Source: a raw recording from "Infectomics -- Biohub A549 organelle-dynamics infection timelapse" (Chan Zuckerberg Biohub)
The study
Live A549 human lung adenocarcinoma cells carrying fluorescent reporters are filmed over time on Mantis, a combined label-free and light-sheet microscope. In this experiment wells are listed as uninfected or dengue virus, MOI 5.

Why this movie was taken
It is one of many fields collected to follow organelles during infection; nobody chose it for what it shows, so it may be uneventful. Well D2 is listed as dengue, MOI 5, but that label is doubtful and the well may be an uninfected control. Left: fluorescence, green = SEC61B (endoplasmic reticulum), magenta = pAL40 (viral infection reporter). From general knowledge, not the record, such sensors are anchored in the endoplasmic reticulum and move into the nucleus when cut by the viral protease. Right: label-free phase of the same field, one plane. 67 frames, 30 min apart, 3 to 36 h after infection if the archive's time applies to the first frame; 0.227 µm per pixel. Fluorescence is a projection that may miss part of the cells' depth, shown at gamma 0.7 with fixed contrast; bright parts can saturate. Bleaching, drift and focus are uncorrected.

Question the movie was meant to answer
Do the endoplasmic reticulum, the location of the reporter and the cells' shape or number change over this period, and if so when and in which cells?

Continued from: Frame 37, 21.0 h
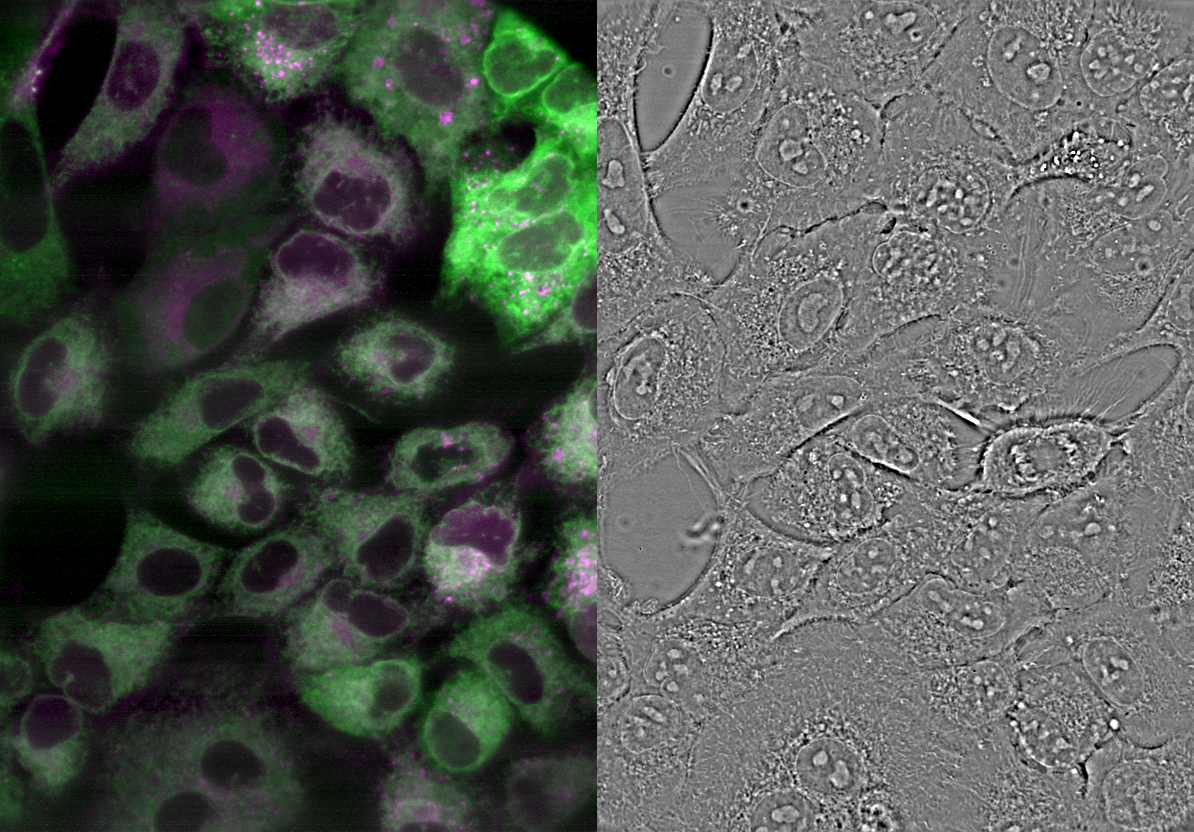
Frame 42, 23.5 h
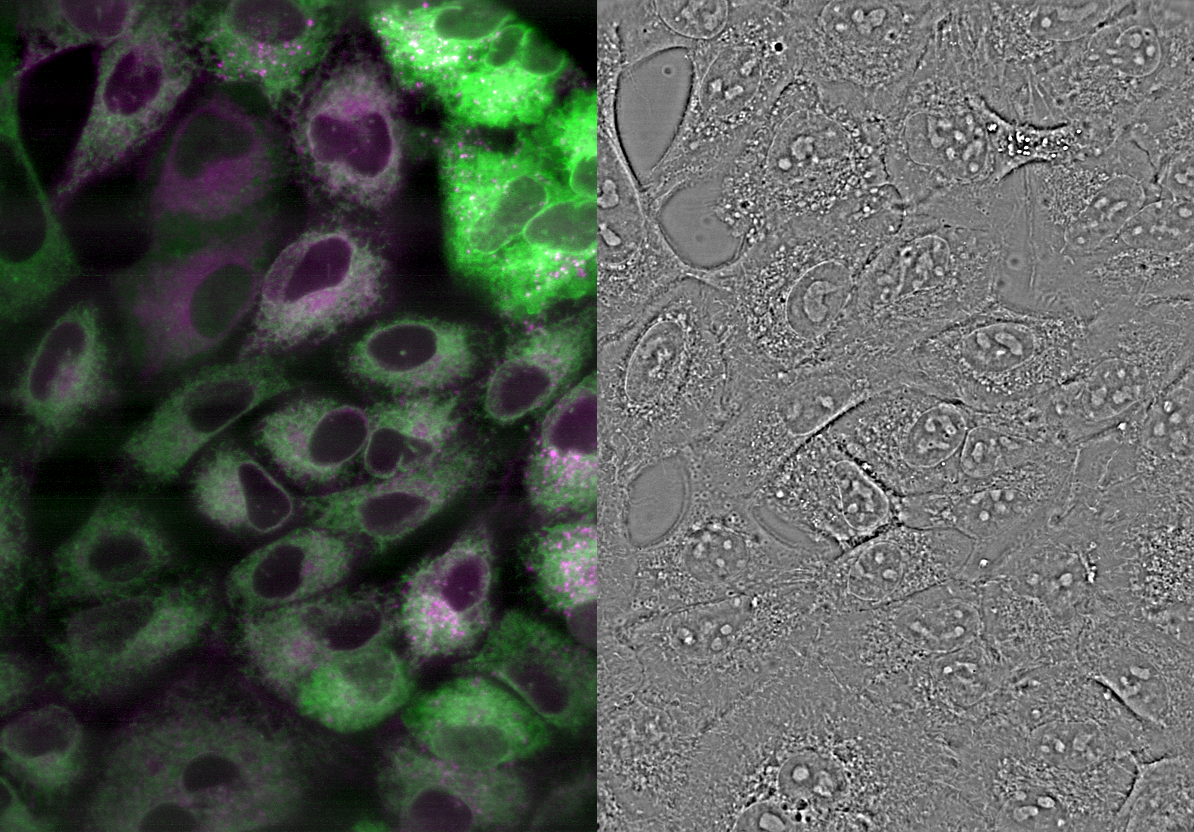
The sheet is growing denser as daughters respread. The mitotic cell above the multilobed nucleus divides by 21.5 h, and SEC61B already rims both crumpled daughter nuclei. The right nucleus expands and smooths by 23.5 h, while the left becomes indented as it crowds its oval-nucleus neighbour, probably through contact pressure or a centrosomal notch. pAL40 clusters in or over both new nuclei fade from them within about an hour, unlike lasting accumulation of freed reporter.

The daughters of the binucleate cell move apart; the upper keeps its membrane creases, and ER veils one side of the lower nucleus. ER clears from the oval nucleus below, leaving one SEC61B spot from 21.5 h onward, probably an envelope tunnel seen end-on. Spreading cells close one gap on the right and narrow those at the left.

The multilobed nucleus becomes a smaller clear area, perhaps from partial ER overlap. No nucleus shows a sustained pAL40 rise, so cleavage remains unsupported; no cell visibly dies.

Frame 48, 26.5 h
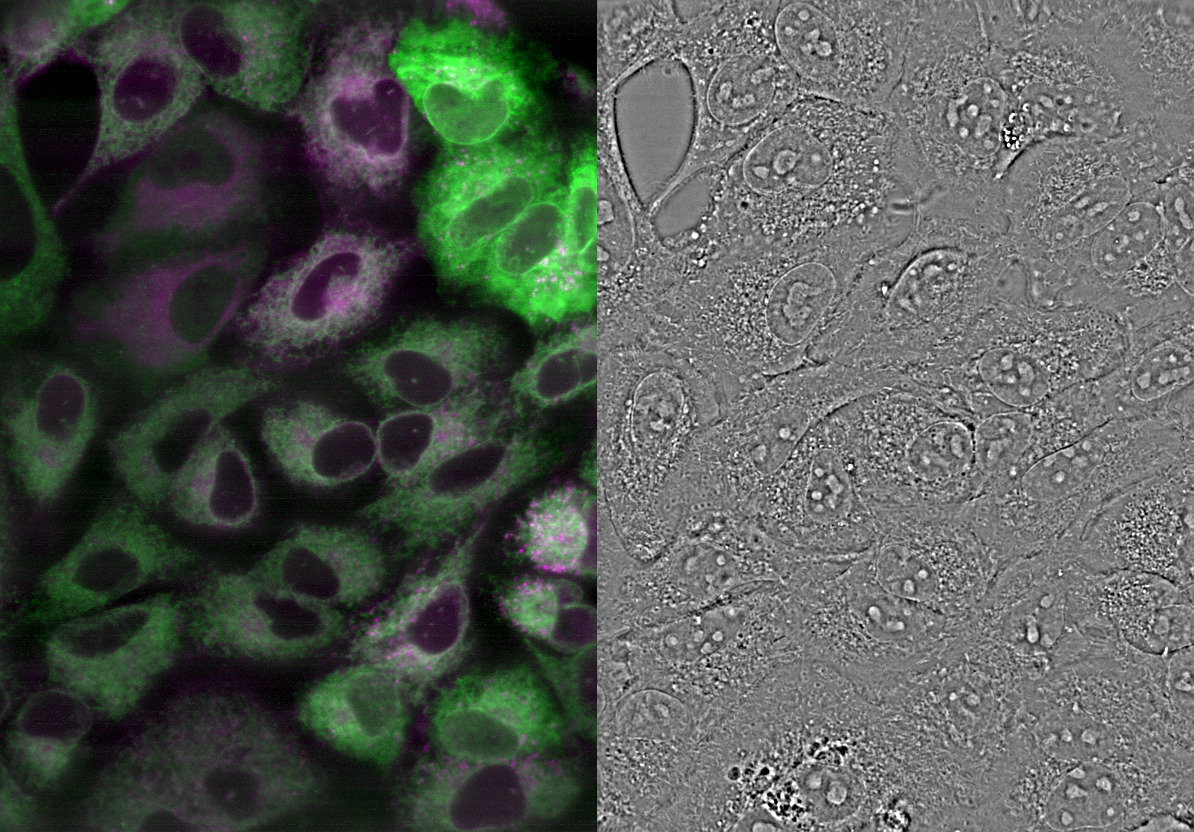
The cells mostly settle and pack rather than divide in the centre. The indented daughter nucleus fills out and smooths from about 25 h, staying pressed against its oval neighbour, so the dent was temporary, whether from contact or a centrosome. The SEC61B spot in the oval nucleus above persists, as expected for a stable envelope fold or tunnel. In the lower daughter of the binucleate cell, ER and pAL40 slide over one side of a narrowing nucleus by 26 h. Both signals rise there together and locally, favouring overlap over cleavage.

The pAL40-rich cell with the multilobed nucleus draws into a long process, dispersing its bright juxtanuclear cluster. One gap at the left closes and another shrinks. At the right margin a granular cell contracts by 25 h, followed by two compact bodies; division is possible.

Dark granules accumulate around the nucleus of the large flat cell at the bottom, perhaps lipid droplets or vacuoles. Its nucleus stays intact, so this is not evident death. No nucleus shows a convincing selective pAL40 rise.

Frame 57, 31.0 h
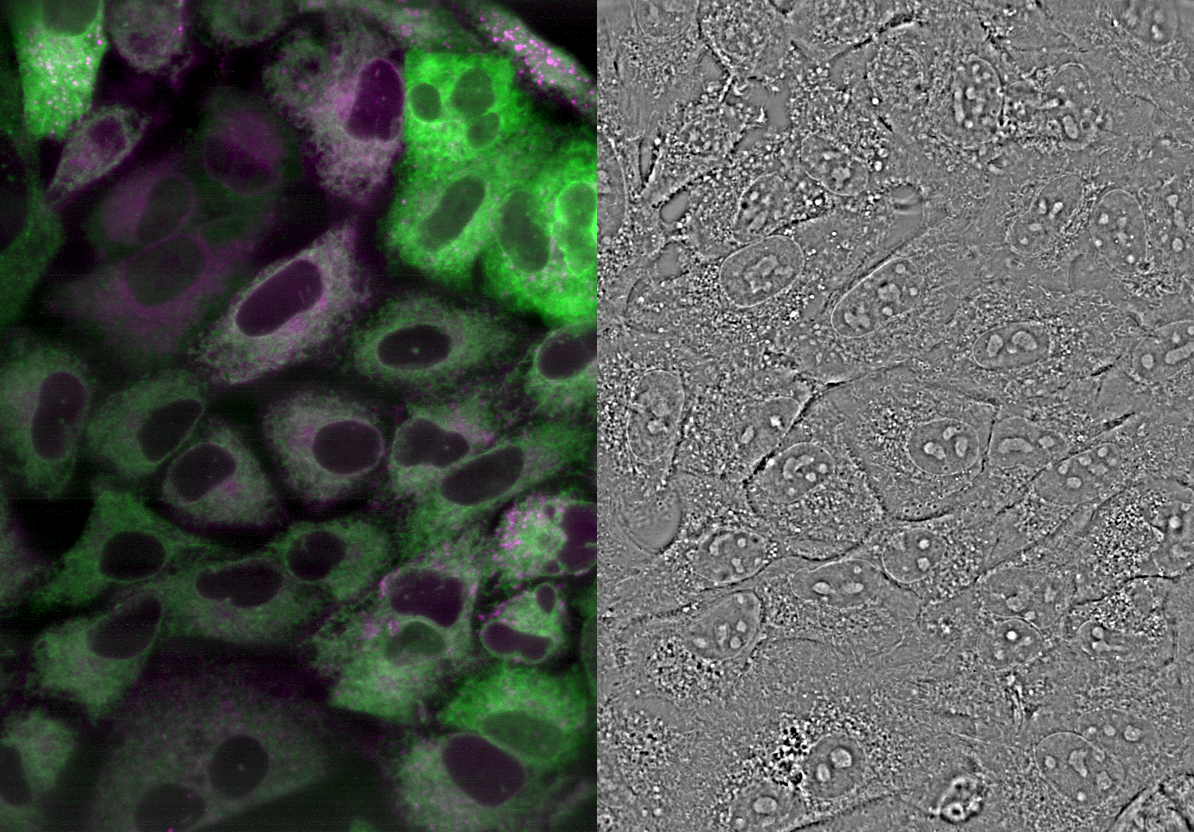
Strong pAL40 expression does not stop cycling this late: the upper cell of the reporter-rich pair divides, and so do its neighbours. It contracts by 29 h around a jagged, reporter-poor area, probably chromosomes and spindle. At 29.5 h it is pinching in two amid retraction fibres, and by 30 h it is two flattening daughters. One daughter of the 7 h division, still beside the left gap, contracts by 30 h and is two rounded bodies at 30.5 h, so its cycle lasted about 23.5 h. The cell to its right has rounded by 30.5 h and is probably dividing too.

In the reporter-rich cell's upper daughter, pAL40 lies beside a narrow nucleus, then hazes over it by 31 h as the nucleus widens. Overlap or cytosol trapped at mitosis could explain this; it does not show cleavage.

In the very SEC61B-rich cell at the upper right, the notched nucleus gives way to several rimmed compartments from 27 h without visible rounding, suggesting deep lobulation, though some could be vacuoles. The right-margin bodies respread; the lower has a bent nucleus plus a small rimmed compartment, perhaps a lobe or micronucleus, supporting division with imperfect segregation. The pAL40-rich cell with the notched nucleus smooths it, and the granular bottom cell stays intact.

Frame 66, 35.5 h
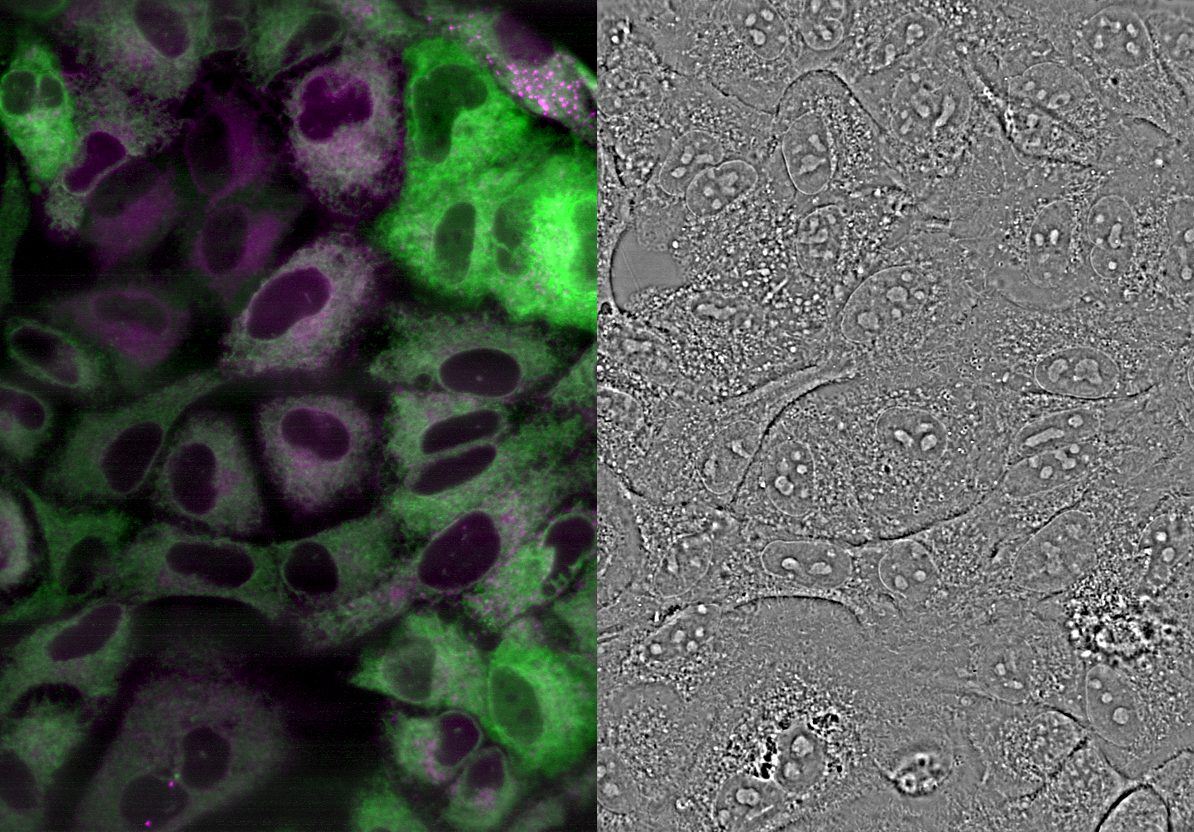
The cells keep dividing late in the series, but one probably dies. At the left margin, and in the other original cell of the reporter-rich pair, cells contract by 34 h and become two by 35 h. The large-nucleus cell at the lower right rounds by 35 h and is two daughters by 35.5 h. A SEC61B-rich cell at the upper left also rounds by 35 h, then respreads with two or three rimmed compartments; mitosis is likely, though two bodies are not clear.

At the right margin, the lower of the two sister cells loses its bent nucleus and small rimmed compartment between 34.5 and 35 h. A compact remnant with SEC61B and pAL40 is left in a refractile clump that has lost most fluorescence by 35.5 h, which suggests fragmentation. Infection, faulty chromosome segregation or unrelated death could explain it. Its sister above still holds an indented nucleus.

In the SEC61B-rich upper-right cell, the compartments merge by 32.5 h into one indented nucleus, favouring lobulation over vacuoles. One nucleus born at 30.5 h is pAL40-bright at 32 h, then fades to about half its cytoplasm's level by 35 h, as expected of cytosol trapped at mitosis. The central squarish cell's nucleus brightens modestly without more SEC61B over it, but its cytoplasm brightens too and stays nearly three times brighter, so bulk cleavage remains unsupported.

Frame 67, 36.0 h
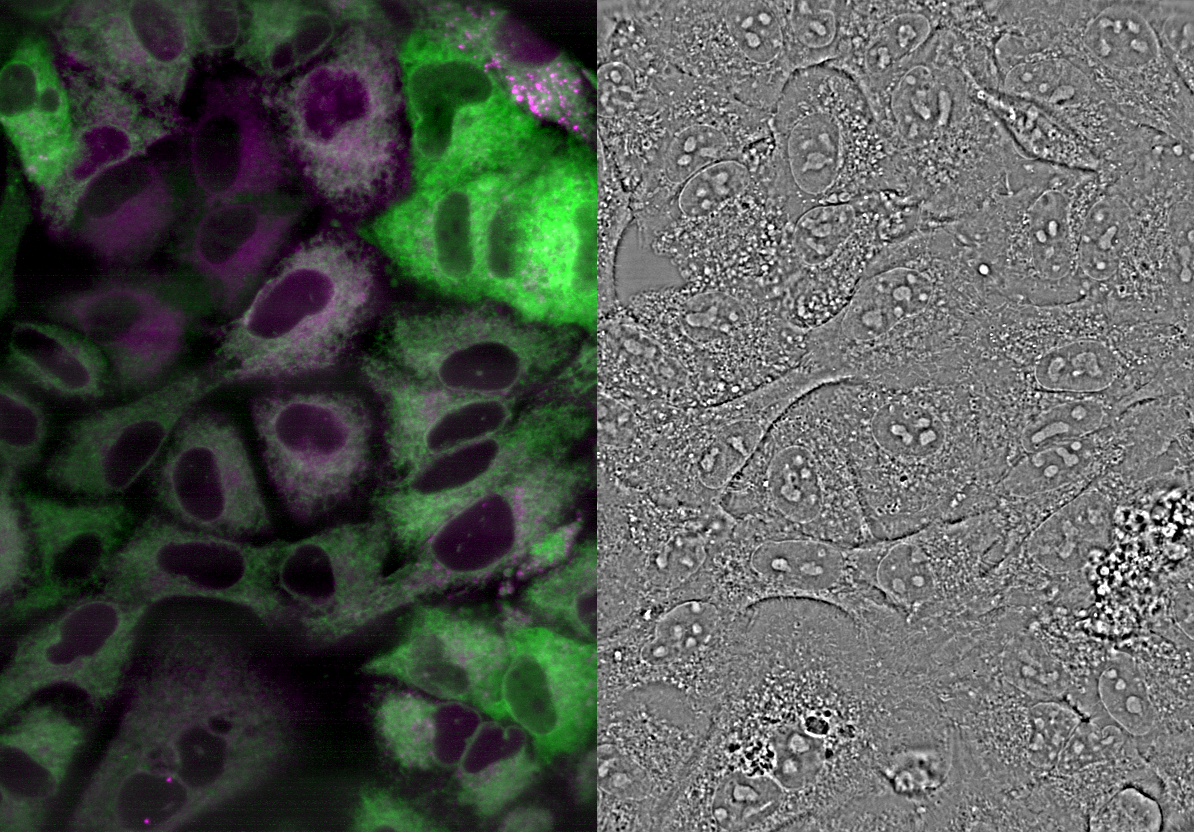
The second sister at the right margin probably dies in the last half hour, after the lower one collapsed by 35 h, while the rest of the sheet stays viable. At 35.5 h it still holds an indented nucleus with small rimmed compartments. By 36 h that nucleus is gone: a compact SEC61B-bright remnant and pAL40-bearing blebs remain, and the refractile clump has spread into its place, which fits apoptotic collapse better than division. Two sisters failing within about an hour suggests damage inherited from their irregular division, or one local stress, perhaps spread from the dying sister; infection cannot be excluded, but neither nucleus became reporter-bright.

The newest daughters at the lower right widen their nuclei, one with a SEC61B-lined cleft, as in earlier post-mitotic pairs. In the granular bottom cell, round ER-free areas clearly match dark bodies in phase, favouring vacuoles or lipid droplets that displace ER.

The central squarish cell's nucleus brightens only slightly further, to about 0.4 of its cytoplasm's level. Over the series, cell number rises, ER mostly keeps its lacy form, and no measured nucleus holds more reporter than the cytoplasm around it, so these cells behave as if uninfected, although no viral antigen is shown.

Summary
In these A549 cells, the ER is one membrane system that includes the nuclear envelope. SEC61B marks it as it deforms with crawling, dividing cells. From 3 to 10 h, cells spread, pull on neighbours and recoil. ER slides over nuclei and clears again, while nuclei fold and smooth, so many apparent changes are mechanical and reversible.

A first clear division finishes by 7 h. More follow from about 12 h and continue to 35.5 h; one daughter from 7 h divides again at about 30.5 h, a cycle of roughly 23.5 h. Cells round, ER surrounds the chromosome region, and SEC61B rims the daughter nuclei within about an hour of separation. Growth, probably with some immigration, turns a loose sheet with about 24 nuclei in view at 3 h into a nearly closed one with nearly 40 at 36 h.

pAL40 stays mainly cytoplasmic. Its brief increases over nuclei mostly coincide with overlying ER, puncta or recent mitosis. Two sister cells at the right margin probably die, one by 35 h and the other by 36 h. Vacuoles or lipid droplets accumulate in a large cell at the bottom.

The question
Cell shape changes throughout, and number clearly rises, especially after 12 h (compare 3, 14, 21 and 36 h). ER reorganises around mitosis (15, 19.5 and 21 h) and thickness changes (6 to 9 h), but lasting ER remodelling across the sheet is not visible. ER displacement by round bodies is confined mainly to the granular bottom cell and is clearest after 34 h.

No cell shows reporter relocation. Nuclear pAL40 stays typically at 0.37 to 0.46 of the surrounding cytoplasm without a rising trend, and never exceeded 0.83 where a nucleus could be measured. In fields of two other dengue-labelled wells of this row, D3 and D4, it passes the cytoplasm in many nuclei from about 9 to 12 h, reaches about twice it by 15 to 18 h in typical cells, and cell death and vacuoles follow. In U2OS cells with a similar reporter, nuclear entry began about 8 h after dengue infection and mock cells showed none (PMC9640912). This field therefore most resembles uninfected cells, supporting the doubt about its label. Failed or very low infection remains possible, because no viral antigen was stained; the row C control fields opened for comparison hold too few cells for a close match.

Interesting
1. A binucleate cell entered mitosis with both nuclei at 19.5 h and became two mononucleate daughters by 20.5 h. Both chromosome sets probably shared a spindle, giving daughters with extra chromosomes. The division is well supported; ploidy is a guess. Live DNA and spindle markers, then chromosome counts, would test it.

2. Bright pAL40 puncta are common at 3 h but scarce in most cells at 36 h, while one upper-right cell keeps many; counted at a fixed brightness, they fall about threefold per cell area. The reporter also dims overall, so bleaching, dilution by division or falling expression may explain much of this, and lysosomal turnover is only one option. I am fairly sure of the decline, not its cause. A lysosome marker, lysosome inhibition and a low-exposure control would help.

3. Two sisters from a probable division at 25 to 25.5 h, the lower one with a bent nucleus and small rimmed compartment and the upper with an indented nucleus and small compartments, collapse within about an hour of each other at 35 to 36 h. Shared faulty segregation might have caused both deaths, or one death may have stressed the other; one pair is weak evidence. Neither nucleus became reporter-bright, which argues against infection. A histone reporter, caspase sensor and viral antigen staining across many cells would separate these causes.

